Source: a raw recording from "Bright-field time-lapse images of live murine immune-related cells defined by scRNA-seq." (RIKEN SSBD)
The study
Single live mouse cells were filmed without labels, then isolated by an automated cell picker and profiled by single-cell RNA sequencing, which gave each cell its type. One set covers three cell lines (T cell, leukemia, hematopoietic progenitor); the other covers primary blood CD4+ T, CD8+ T and B cells.

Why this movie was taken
It is one of many single-cell recordings in a collection pairing live appearance with a sequencing-defined type. This cell was assigned to the leukemia line; the three lines were apparently imaged as a mixture (inferred from the file name). Greyscale bright field, Nikon Ti2-E, 20x objective, one focal plane; brightness is optical contrast and depends on focus, not a reporter. 30 frames, 1 min apart, 0 to 29 min. The field is a 32 x 32 µm crop, enlarged 4x to 0.08 µm per pixel, with one fixed contrast and no averaging. The crop appears to be re-centred on the cell, so travel across the dish cannot be read. No treatment or control is recorded; medium, temperature and substrate are unknown.

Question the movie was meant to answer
No specific question is stated for this file; what do this cell's outline, surface and visible interior look like over 29 min, and do they change?

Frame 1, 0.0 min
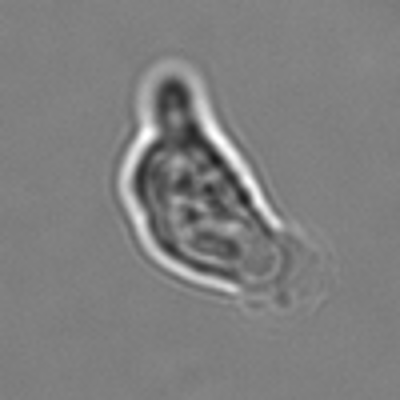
This leukemia-line cell is strongly polarised, the form blood cells take when they crawl. In migrating leukocytes generally, Rac-driven branched actin pushes a flat lamellipodium forward, while RhoA and myosin II contract the rear into a narrow uropod; membrane tension and microtubules help keep the two ends distinct. The nucleus and most organelles ride in the thicker body between them.

Here the cell is about 22 µm long and 10 µm across the body. One end narrows into a thick, blunt knob that looks like a uropod, and the opposite end spreads into a faint, ruffled sheet thin enough to barely refract light, as expected of a lamellipodium lying on the substrate. The intact, sharply refractile body margin suggests a living cell with its membrane sealed. Inside, the dark and light granules are probably organelles and perhaps chromatin texture, but without labels I cannot draw the nuclear boundary. The smooth, rounded area just behind the sheet could be a vacuole, a nuclear lobe or a bulge of clear cytoplasm.

A single frame cannot prove migration, and the re-centred crop hides travel. The coming 29 minutes test whether the front keeps remodelling, whether the rear retracts, and whether this polarity lasts.

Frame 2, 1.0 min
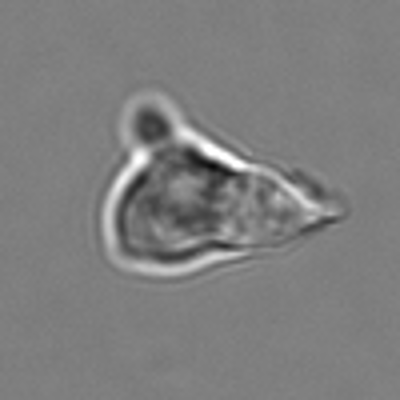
The cell has rebuilt its front within a minute while keeping its polarity. The broad, faint sheet is gone, and in its place the cell extends a granular wedge that tapers to a point with a small fold beside it, turned about 30° from the old heading. Leukocytes generally steer this way: branched actin disassembles along part of the leading edge and assembles at another, so the favoured side becomes the new front.

Granular cytoplasm now fills most of the wedge, so the body contents have followed the protrusion, probably pushed by cortical contraction behind. The smooth rounded area is no longer visible, which favours a transient bulge of clear cytoplasm over a stable vacuole, although a focus change could also hide it.

The rear knob has shortened from about 4 to 3 µm and rounded up above a narrow neck, consistent with actomyosin contracting the uropod. Its blurred interior suggests it sits off the focal plane, perhaps lifted from the substrate.

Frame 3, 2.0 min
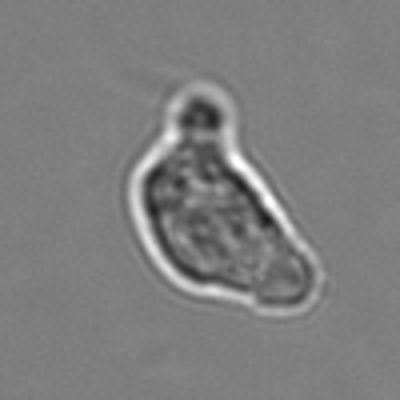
The cell swings back to the heading it had at 0 min, replacing its pointed wedge with a blunt, clear lobe about 4 µm wide. Its long axis turns about 35° in the opposite direction to the last turn, so the swing at 1 min was a brief side excursion and not the start of a sustained turn. Granules stop at the lobe's base, as in the clear bulge at 0 min, and the lobe now has its own outer margin on the same side of the cell. That suits an organelle-free protrusion formed again at a favoured site better than a stable vacuole. Such a zone could be a pseudopod whose dense actin mesh excludes organelles, or a bleb inflated where myosin-driven pressure lifts membrane off the cortex. The smooth, rounded outline and the step at its base suit a bleb, but blebs grow over tens of seconds (PMC9337749), so one-minute sampling cannot decide.

The rear knob persists through the swing, still about 3 µm across, so polarity holds while the front is remade. A stable rear could also explain why the cell falls back to its old axis. The knob's interior now resolves into granules and joins the body through a clear neck, so it is probably a uropod carrying organelles. A faint streak trailing from it may be a retraction fibre, a thin membrane tether left on the substrate.

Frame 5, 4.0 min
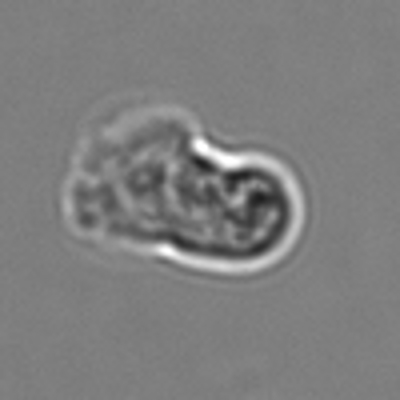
The cell collapses its polarity and then rebuilds it within two minutes. By 3 min it has drawn in both the clear lobe and the rear knob and rounded to about 10 by 12 µm, probably because adhesion weakened and contraction spread around the whole cortex. The earlier view that polarity simply holds through turns was therefore too strong.

By 4 min the cell has spread a broad, faint, ruffled sheet like the one at 0 min, with its axis now about 140° from the 2 min heading. Rac-driven branched actin probably flattens this side, while myosin II keeps the opposite end rounded and strongly refractile. Paired notches at mid-body mark where the flat front meets the thick rear.

Coarse dark granules sat near the knob at 2 min, on one flank of the rounded cell at 3 min, and fill the new rear at 4 min. The rounded cell may thus have kept an internal bias, though body rotation could contribute to the turn.

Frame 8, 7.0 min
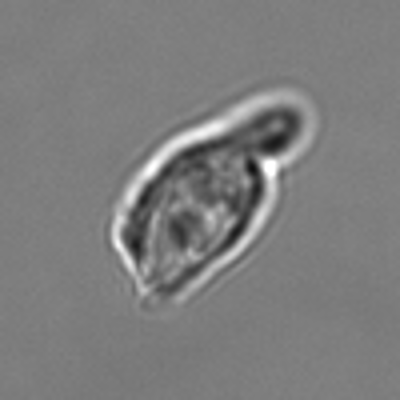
The cell re-forms its narrow uropod and keeps it through a turn, so the polarity rebuilt at 4 min lasts. The fastest step comes first: by 5 min the thick rear, about 9 µm wide, has emptied forward into a broad body, leaving a knob about 5 µm across. Probably RhoA-driven myosin II constricted the rear cortex and pushed cytoplasm into the front. By 6 min the cell has stretched from about 16 to 21 µm, with a drawn-out neck and a longer, pear-shaped knob. An uneven cytokinetic furrow could look similar, but the constriction does not progress, and a like knob came and went earlier.

By 7 min the broad front has narrowed to a taper with only a small faint tip, turned about 45°, and the knob bends to one flank. Branched actin has probably become confined to that tip.

Coarse granules now lie in both body and knob, which weakens my idea that they mark a lasting internal bias. A steadier internal landmark is a dark, rounded patch 2–3 µm across with a paler surround, ahead of the knob at 4, 5, 6 and 7 min. Its recurrence through such large shape changes suggests a real structure, perhaps a nucleolus in a nucleus carried in the body, or a vesicle; focus alters its outline too much to choose.

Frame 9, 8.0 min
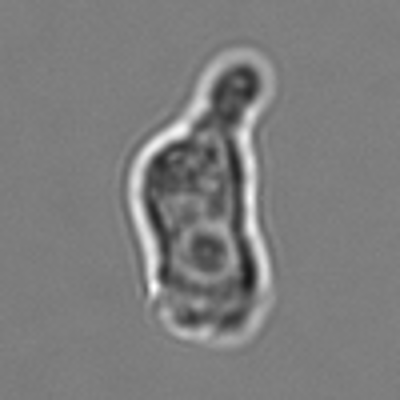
The cell has widened its front again, turned it about 30° and kept its uropod, so steering continues without loss of polarity. The small tip at 7 min has given way to a blunt, folded front about 8 µm across. Paired shoulders set it off from the body, so branched actin probably spread back along the whole leading edge. Its dark and light folds suggest ruffles rather than a smooth bleb.

Behind it the body has narrowed by about 1–2 µm, and the knob has swung from the flank into line with the new axis. Lateral cortical tension plus forward traction would do both, although the re-centred crop hides whether the rear was dragged or the front advanced.

The dark patch that rode ahead of the knob from 4 to 7 min is now at its sharpest, a rounded structure about 4 µm across with a dark core and complete pale rim just behind the front, while coarse granules crowd the rear of the body. It has probably come closer to the focal plane, and need not have newly formed, which makes a macropinosome just taken in at the ruffles less likely. A nucleolus in a nucleus or a longer-lived vacuole both fit; organelles packed behind it suit the nucleus-first order of crawling lymphocytes, in which the uropod trails the nucleus-bearing body (PMC2276041).

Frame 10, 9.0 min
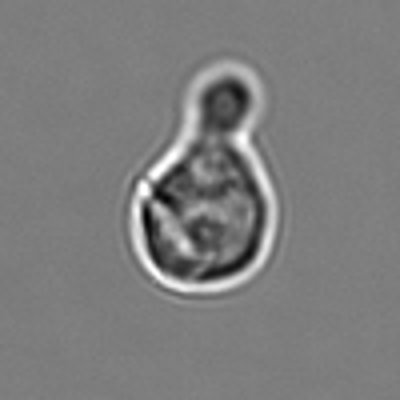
The cell withdraws its front but keeps its uropod, so the two ends can be controlled separately. The folded front at 8 min is gone, replaced by a smooth, strongly refractile margin. The cell has shortened from about 22 to 17 µm while its body has widened from about 8 to 10 µm. Branched actin at the front has probably disassembled or lost its adhesion, letting cortical tension round the body. At 3 min the cell drew in both ends; now the knob stays about 4 µm across on its neck, so rear myosin II contraction probably persists.

An oblique crease runs from a notch in one flank across the front of the body, setting off a smooth, fairly granule-poor lobe. This could be the retracted sheet folded against the body, or a new bleb or pseudopod starting to the side; if it is a new front, the cell should turn that way next.

The dark-cored structure persists behind the front, though its pale rim is now incomplete. That favours a real internal body over a passing surface fold, but does not separate vacuole from nuclear feature.

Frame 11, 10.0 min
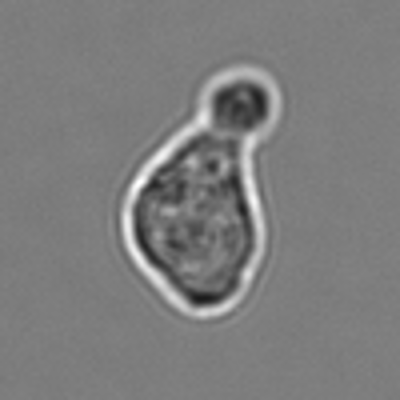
The cell resumes elongating while keeping its uropod, but now with a tapered nose instead of a spread sheet. It has lengthened from about 17 to 19 µm, and its front narrows to a blunt tip. The tip's strongly refractile margin suggests a thick protrusion, probably driven by cortical pressure or a small actin patch, with no flat lamellipodium visible.

The oblique crease and flank notch have smoothed out, and the axis has barely turned, so the side lobe did not become a new front. That favours a retracted sheet folded against the body and then reabsorbed, although a short-lived bleb also fits.

The uropod has rounded to about 4.5 µm and sits closer to the body on a shorter neck about 3 µm wide. Continued ring-like cortical tension there would explain the sharp notches.

The dark-cored structure behind the front is no longer recognisable among scattered granules. This weakens my case at 9 min for a lasting internal body, though it may have moved or left focus.

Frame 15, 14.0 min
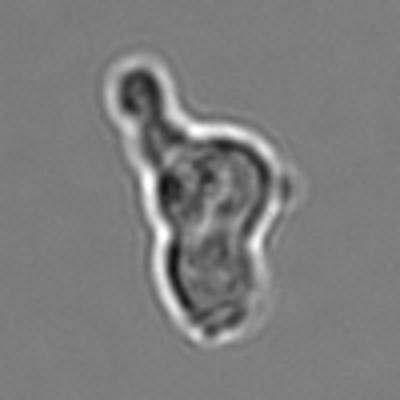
The cell goes through a stretch, recoil and stretch cycle while keeping its uropod, and it very probably crawls forward as it does so. By 11 min the tapered nose has opened into a faint, folded front about 10 µm wide, probably through renewed branched actin. A dark patch inside a pale arc lies in this front, so the structure lost from view at 10 min had probably only left focus. By 12 min the uropod is drawn out to about 7 µm. It then shortens to about 4 µm at 13 min as the cell contracts to 18 µm, and both extend again by 14 min (cell about 23 µm). Traction at the front pulling against a rear that sticks and then slips would explain this.

A small body about 9 µm ahead of the cell at 11 min almost touches its front at 12 min, and the uropod closes a similar distance. If that body is fixed, the cell moved roughly 7 µm in a minute, the first evidence of travel; drift remains possible, but the motion is along the cell's own front.

A very thin lamella spreads along one front flank at 13 min, and the cell has turned slightly that way by 14 min. A dark speck on that flank could be a remnant of the lamella or the small body. If it is the body, the cell has advanced about 14 µm past it in two minutes, keeping a speed near 7 µm/min through both recoil and stretch. The mid-body waist probably reflects cortical contraction.

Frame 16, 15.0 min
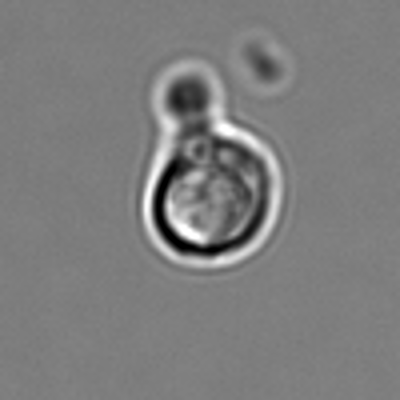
The cell withdraws its whole front and rounds its body while the uropod persists, repeating the 9 min state more completely. It shortens from about 23 to 15 µm, the mid-body waist vanishes, and a smooth, strongly refractile margin encloses a body about 10 µm across. Branched actin at the front has probably disassembled or lost its adhesion, letting cortical tension pull the body into a taller, rounder shape. The rear neck shortens too, and the blurred knob is probably lifted off the substrate.

The small body now lies free beside the uropod, so the flank speck at 14 min was probably this body rather than a lamella remnant. If it is fixed, the rear advanced roughly 12 µm and the front only about 4 µm, as when a stuck rear releases and catches up; drift or a shed fragment remains possible.

A ringed structure about 2 µm wide at the neck base is probably a vesicle, and the pale, rounded area in the body could be nucleus, although rounding also changes how the cell focuses light.

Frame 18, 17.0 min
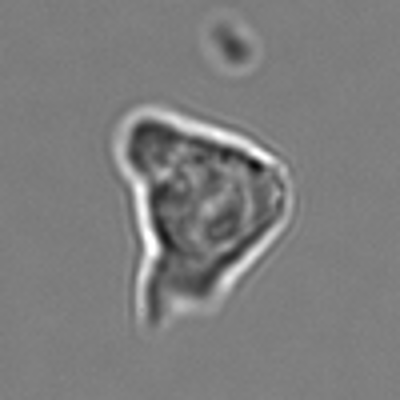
The cell dismantles its uropod and loses its single front-rear axis, and for two minutes several sites compete to lead. By 16 min the knob kept since 5 min has been absorbed into a lens-shaped body about 18 µm long, probably as rear myosin II constriction relaxed. Thin protrusions now occupy both ends: a ruffled tip about 60° from the old uropod and a clear, folded sheet opposite, so branched actin is probably assembling at both.

By 17 min the body is pulled into a triangle, with a thick blunt corner, a small, thin, clear edge, and a blurred, forked extension probably lifted off the substrate. Its straight sides suggest a cortex under tension between these points. Travel stalls as polarity fails: the cell's centre moves about 5 µm from the small body by 16 min, but less than 1 µm by 17 min, as expected if opposed fronts cancel each other. That body keeps the same tilt in all three frames from 15 min, so it is probably stuck down and a fair landmark, though drift is not excluded.

A dark oval about 2.5 µm long lies inside a pale arc in both frames. A nucleolus within the nucleus would fit, though a vesicle remains possible.

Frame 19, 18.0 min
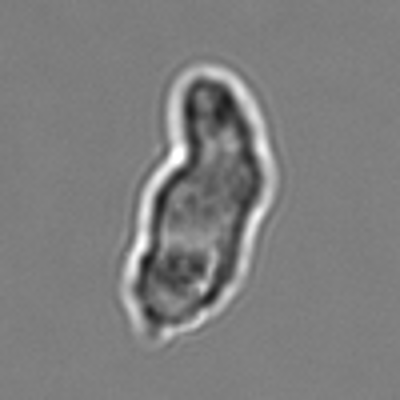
The cell settles the competition between its protrusions within a minute and regains a single long axis. The blurred, forked extension seen at 17 min has become a broad, granule-filled end with an irregular, finely ruffled margin. The thin side edge is gone, and the thick opposite corner has become a blunt knob about 4 µm across on a short shoulder. This looks like a new front and uropod, probably because Rac activity became concentrated at one site while RhoA and myosin II narrowed the flanks and rear. The cell stretches to about 20 µm, as cytoplasm probably flows into the winning extension.

The small body is no longer visible beyond the knob. If it is fixed, the cell moved at least 5 µm away from it, toward the ruffled end; drift, or the knob covering it, remains possible.

A dark granule cluster beside a bright, curved line now lies near the front. It may be the oval and arc from 17 min carried forward, but its changed form weakens the nucleolus reading, and a membrane fold also fits.

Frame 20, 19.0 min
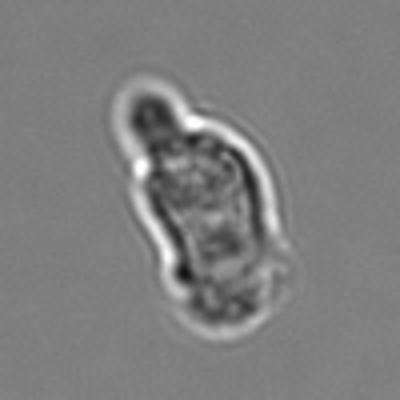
The cell consolidates the polarity it regained at 18 min, which supports reading the ruffled end as the front and the knob as the uropod. Sharp notches now cut in on both sides of the knob, where at 18 min there was a step on one flank only, so RhoA-driven myosin II has probably tightened around the whole rear neck. The body behind the front broadens slightly while total length stays near 20 µm, suggesting that cytoplasm is redistributed rather than the cell simply stretched.

The front turns about 30° and becomes a rounded, weakly refractile cap, thinner than the body and set off by paired shoulders, as at 8 min. Frayed folds on one shoulder are probably ruffles where branched actin lifts off the substrate, although a retracting remnant of the old margin also fits.

A dark patch about 2.5 µm across, with a pale crescent ahead of it, remains behind the front, but the bright curved line has gone. That line was therefore probably a passing fold, and the patch may be the internal structure from 17 min, nucleolar or vesicular.

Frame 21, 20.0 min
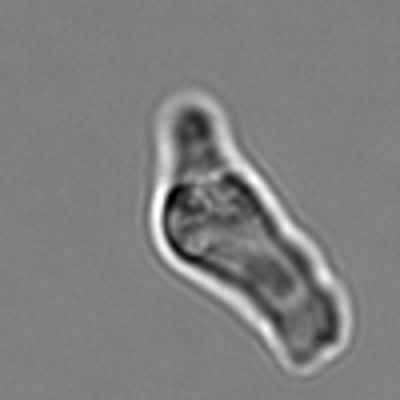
The cell elongates and narrows its front while turning it another 25° or so in the direction it began at 19 min. It lengthens from about 20 to 23 µm, and the front half tapers to about 6 µm with straight, strongly refractile flanks. Lateral cortical tension probably squeezes cytoplasm forward while branched actin is confined to the blunt, notched tip. The frayed folds have gone, so they were transient, whether ruffles or a retracting remnant.

The uropod lengthens to about 6 µm and bends away from the body's new axis, as if the rear lags or stays attached while the body turns. Its sharp notches have smoothed into a broad base, so the rear constriction I inferred at 19 min has relaxed or been stretched out.

The dark patch persists behind the front with its pale arc, now about 4.5 µm long and aligned with the new axis. This favours a soft internal body over a surface fold; deformation that fast makes a nucleolus less certain than a vesicle or nuclear lobe.

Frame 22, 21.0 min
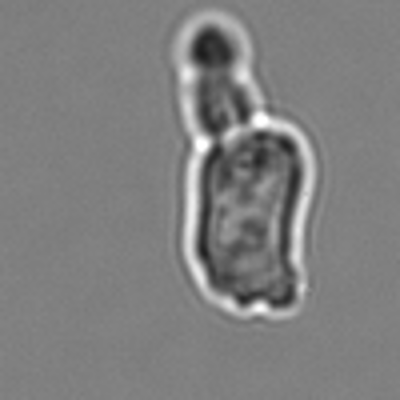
The cell pinches its rear off from the body again and draws the uropod out, while the front shortens and thickens. The uropod grows from about 6 to 8.5 µm, yet total length stays near 23 µm because body and front together shorten. Paired sharp notches return at the uropod's base, so the smoothing at 20 min was brief, and a second, shallower constriction sets off a dark knob about 4 µm across. RhoA-driven myosin II has probably tightened at the base again. The beaded outline could reflect two contractile zones, or organelle-packed cytoplasm bulging within a stretched stalk held by adhesion.

The body swings back roughly 30° into line with the uropod, reversing the turn at 20 min, as rear tension could do. The taper has filled out to a body about 8 µm wide, its blunt front ending in two small lobes with a notch between. Branched actin may be patchy there, or the edge may be folding as it retracts.

The elongated dark patch and its pale arc are no longer distinct; a smaller mid-body patch may be the same structure, but its identity stays open.

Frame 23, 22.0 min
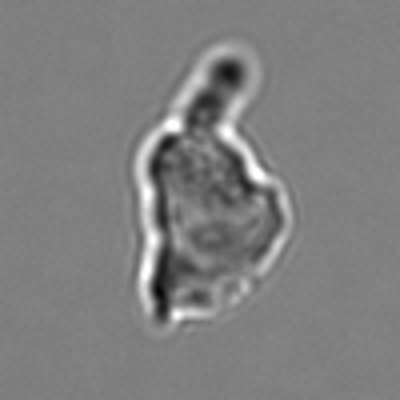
The cell spreads its front sideways again while its rear narrows, so protrusion and rear squeezing now run together. The two-lobed front has opened into a lopsided fan, and the body and front widen from about 9 to 11 µm. One flank bulges beyond a sharp shoulder, with a thin, weakly refractile margin broken by small folds, probably ruffles built by branched actin. The opposite flank stays thick and ends in a narrow spike, perhaps a folded edge or a part still held by adhesion.

The uropod shortens from about 8.5 to 6.5 µm, thins and swings roughly 35°, so some of its cytoplasm has probably moved into the body. Its outer constriction smooths out while two dark masses remain inside, favouring packed organelles over a second contractile zone.

A dark oval about 4 µm long, with a pale centre, again lies within a pale arc behind the front, in a smooth zone ahead of the granules. That revives the nucleolus-in-nucleus reading, although a vesicle still fits.

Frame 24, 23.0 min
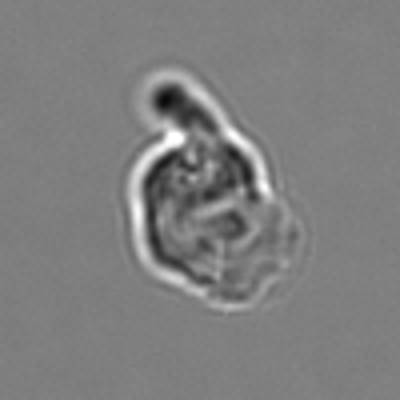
The cell commits its front to the flank that bulged at 22 min and swings its uropod to the opposite side, completing a turn with polarity intact. That flank has flattened into a faint, folded sheet about 9 µm across, so thin that the body's refractile margin stops where it begins; branched actin is probably spreading it over the substrate, as at 4 min. The competing flank has drawn in its spike and rounded up under a smooth, thick margin, consistent with a released adhesion or reabsorbed fold and dominant cortical tension.

The uropod shortens from about 6.5 to 5 µm and pivots roughly 70°, into line with the new front. A rear so mobile is probably only weakly attached, and its blurred, dark tip suggests it is lifted off the substrate.

The dark patch, now about 3 µm long, sits at the base of the sheet between a bright line and a pale arc. A similar line came and went at 18 min, so folds may contribute, and nucleolus versus vesicle remains unresolved.

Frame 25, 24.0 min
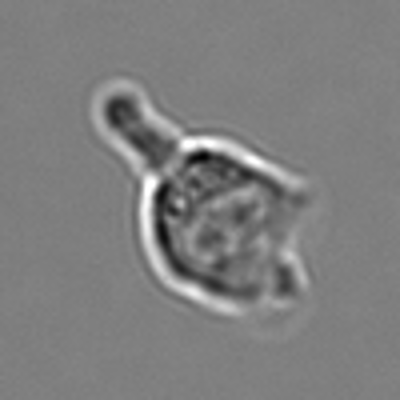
The cell lengthens along the axis it set at 23 min, stretching from about 19 to 21.5 µm, but its front loses its single sheet. The folded lamella has been cut back to a concave edge between two corners, one a small, thick tab. Branched actin has probably collapsed in the middle while the corners stay adherent or keep protruding, leaving two possible leading sites, as at 21 min. A faint rim beyond the tab could be a very thin lamella, though defocus could also produce it.

The uropod straightens and extends from about 5 to 7 µm, with notches on both sides of its base, so myosin II probably tightens the neck while the rear lags. Its sharper tip suggests it has come back toward the focal plane.

Granules now crowd the rear, behind a smoother, pale-edged zone about 6 µm across containing two dark patches. This looks more like a nucleus with nucleoli or dense chromatin than a vesicle, and the bright line at 23 min may have been its edge rather than a fold.

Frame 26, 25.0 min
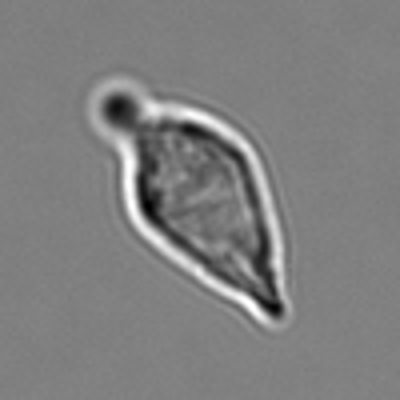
The cell loses its spread front, and its body fills back toward the uropod, so it is nearly spindle-shaped. Of the two corners competing at 24 min, only the side with the thick tab still projects. The gap between them has closed into a point with a dark tip, flanked by straight, strongly refractile margins. Branched actin has probably disassembled there while adhesion holds the tip and cortical tension straightens the sides. A pale line along the taper may be the collapsed sheet folded lengthwise.

The uropod shortens from about 7 to 3.5 µm as its stalk merges into the body, leaving a round, blurred knob, probably lifted off the substrate. Total length barely changes, so cytoplasm has been redistributed. The point could be a weak front or a tethered, retracting edge; if tethered, polarity may reverse.

The two dark patches have given way to faint oblique bands, which weakens the nuclear reading at 24 min, although nuclear deformation or a focus shift could hide them.

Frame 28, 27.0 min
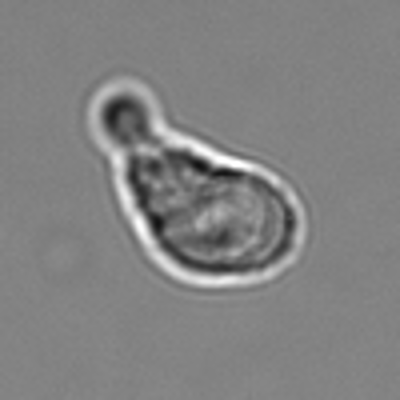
The cell clears its pointed front and contracts into a rounded one while keeping its uropod, so the polarity reversal I raised at 25 min did not happen. By 26 min the front is a broad, crumpled body with a clear, weakly refractile lobe. A bright crease crosses it to a small flank spike, probably what remains of the point and pale line at 25 min, which supports a collapsed, folded sheet. By 27 min crease, spike and lobe are gone and a smooth, refractile margin encloses a front about 10 µm wide. Adhesion at the spike probably released, letting cortical tension absorb the spare membrane.

The uropod stretches to about 7 µm, then shortens to about 4 µm as its stalk merges with the body, another stretch and recoil cycle.

Granules crowd the rear behind a smooth zone about 7 µm across, edged by a pale arc and containing a dark patch. This strengthens the nuclear reading again, though rounding could add the arc optically.

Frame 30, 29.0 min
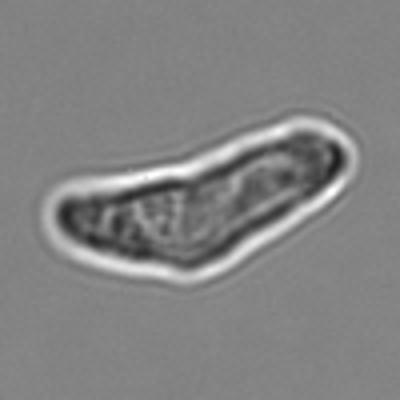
The cell makes one more spread-and-stretch move, then loses its distinct uropod as the film ends. By 28 min a thin, folded sheet about 5 µm deep reappears ahead of the rounded body, probably through renewed branched actin, while the knob persists. By 29 min the sheet is gone and the knob has merged into a bent, blunt-ended cylinder about 24 µm long and 6 µm wide. Cortical tension along the flanks probably squeezed cytoplasm into both ends as the rear constriction relaxed; adhesion at the ends could also stretch it.

Internal order survives: granules stay at the old rear, and the smooth, pale-edged zone with its dark patch lies forward, now elongated. A deformable nucleus with a nucleolus or dense chromatin fits best, though unproven without a label.

Over 29 min, then, this leukemia cell repeatedly rebuilt its front, usually kept a uropod through turns, and lost or re-formed that rear within minutes. The outline never settled, and no division or death is visible.

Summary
Crawling blood cells generally push forward with Rac-driven branched actin and squeeze their rear into a uropod with RhoA and myosin II (reviewed for T cells in PMC2808253). This leukemia cell's shape changes fit that scheme, though no molecule was labelled. It began polarised, with a thin ruffled sheet opposite a rear knob, swung its front about 30° aside at 1 min and swung back by 2 min. It rounded at 3 min, spread a new sheet at 4 min and re-formed its uropod by 5 min. That uropod lasted to 15 min while the front spread (8 min), withdrew (9 min), regrew and withdrew again (15 min), probably as cortical tension overcame protrusion and adhesion. At 16–17 min the uropod was absorbed and several protrusions competed. By 18 min one axis had won. Front remodelling, turns and uropod stretch and recoil followed to 28 min. At 29 min the cell was a bent cylinder without a distinct uropod. Measured against one small body that it appears to pass, the cell moved about 33 µm from 11 to 16 min, roughly 7 µm/min along its own front, then less than 1 µm in the next minute while several protrusions competed. The body kept the same tilt at 15–17 min, so it is probably stuck down and the motion is probably crawling, but drift remains possible.

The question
The movie answers clearly that the outline and surface change throughout, within the limit of one-minute sampling. The cell is polarised at 0 and 8 min, rounded at 3 min, triangular with competing protrusions at 17 min, fan-fronted with a long uropod at 22 min and cylindrical at 29 min. Its margin alternates between thin, folded sheets and a thick, smooth edge. The interior is answered only partly: granules and a dark patch with a pale surround recur (4–9, 11, 16–17, 19–20, 22–23 and 27–29 min), but focus and rounding alter their appearance and their identities are unproven. Travel can be estimated only while the small body is in view. One cell cannot show which features distinguish leukemia cells: a second leukemia recording keeps a rear knob for all 29 min, whereas a third shows no comparable lasting knob in the frames compared.

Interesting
First, the front seems less stable than the rear. The cell withdrew its front at 9, 15 and 27 min while keeping the knob, which was missing only at 3–4, 16–17 and 29 min. The second leukemia cell likewise kept its knob while its front was remade. Rear contractility may store polarity between protrusions; microtubules are another candidate, since T cells without them lose a stable uropod and turn often (PMC2808253). Confidence is moderate. Actin and myosin reporters imaged every few seconds, with Arp2/3, ROCK or microtubule inhibition, would test it.

Second, the uropod stretched and recoiled repeatedly (12–14 and 20–27 min), as if the rear sticks and slips. From 14 to 15 min the rear advanced about 12 µm and the front only 4 µm relative to the small body. Confidence is low to moderate, because cytoplasmic flow could do the same. Uncropped imaging with fixed beads, plus interference reflection or traction microscopy, would separate them.

Third, the smooth zone often lay ahead of the granules (8, 22, 27, 29 min), suggesting a deformable nucleus carried forward with organelles behind. In other leukocytes the nucleus sits in the main body ahead of the uropod (PMC2276041) and lysosomes gather in the uropod (PMC8184920). Confidence is moderate for the order and lower for the nucleus; a vesicle remains possible. Live DNA, nucleolar and organelle dyes would decide.

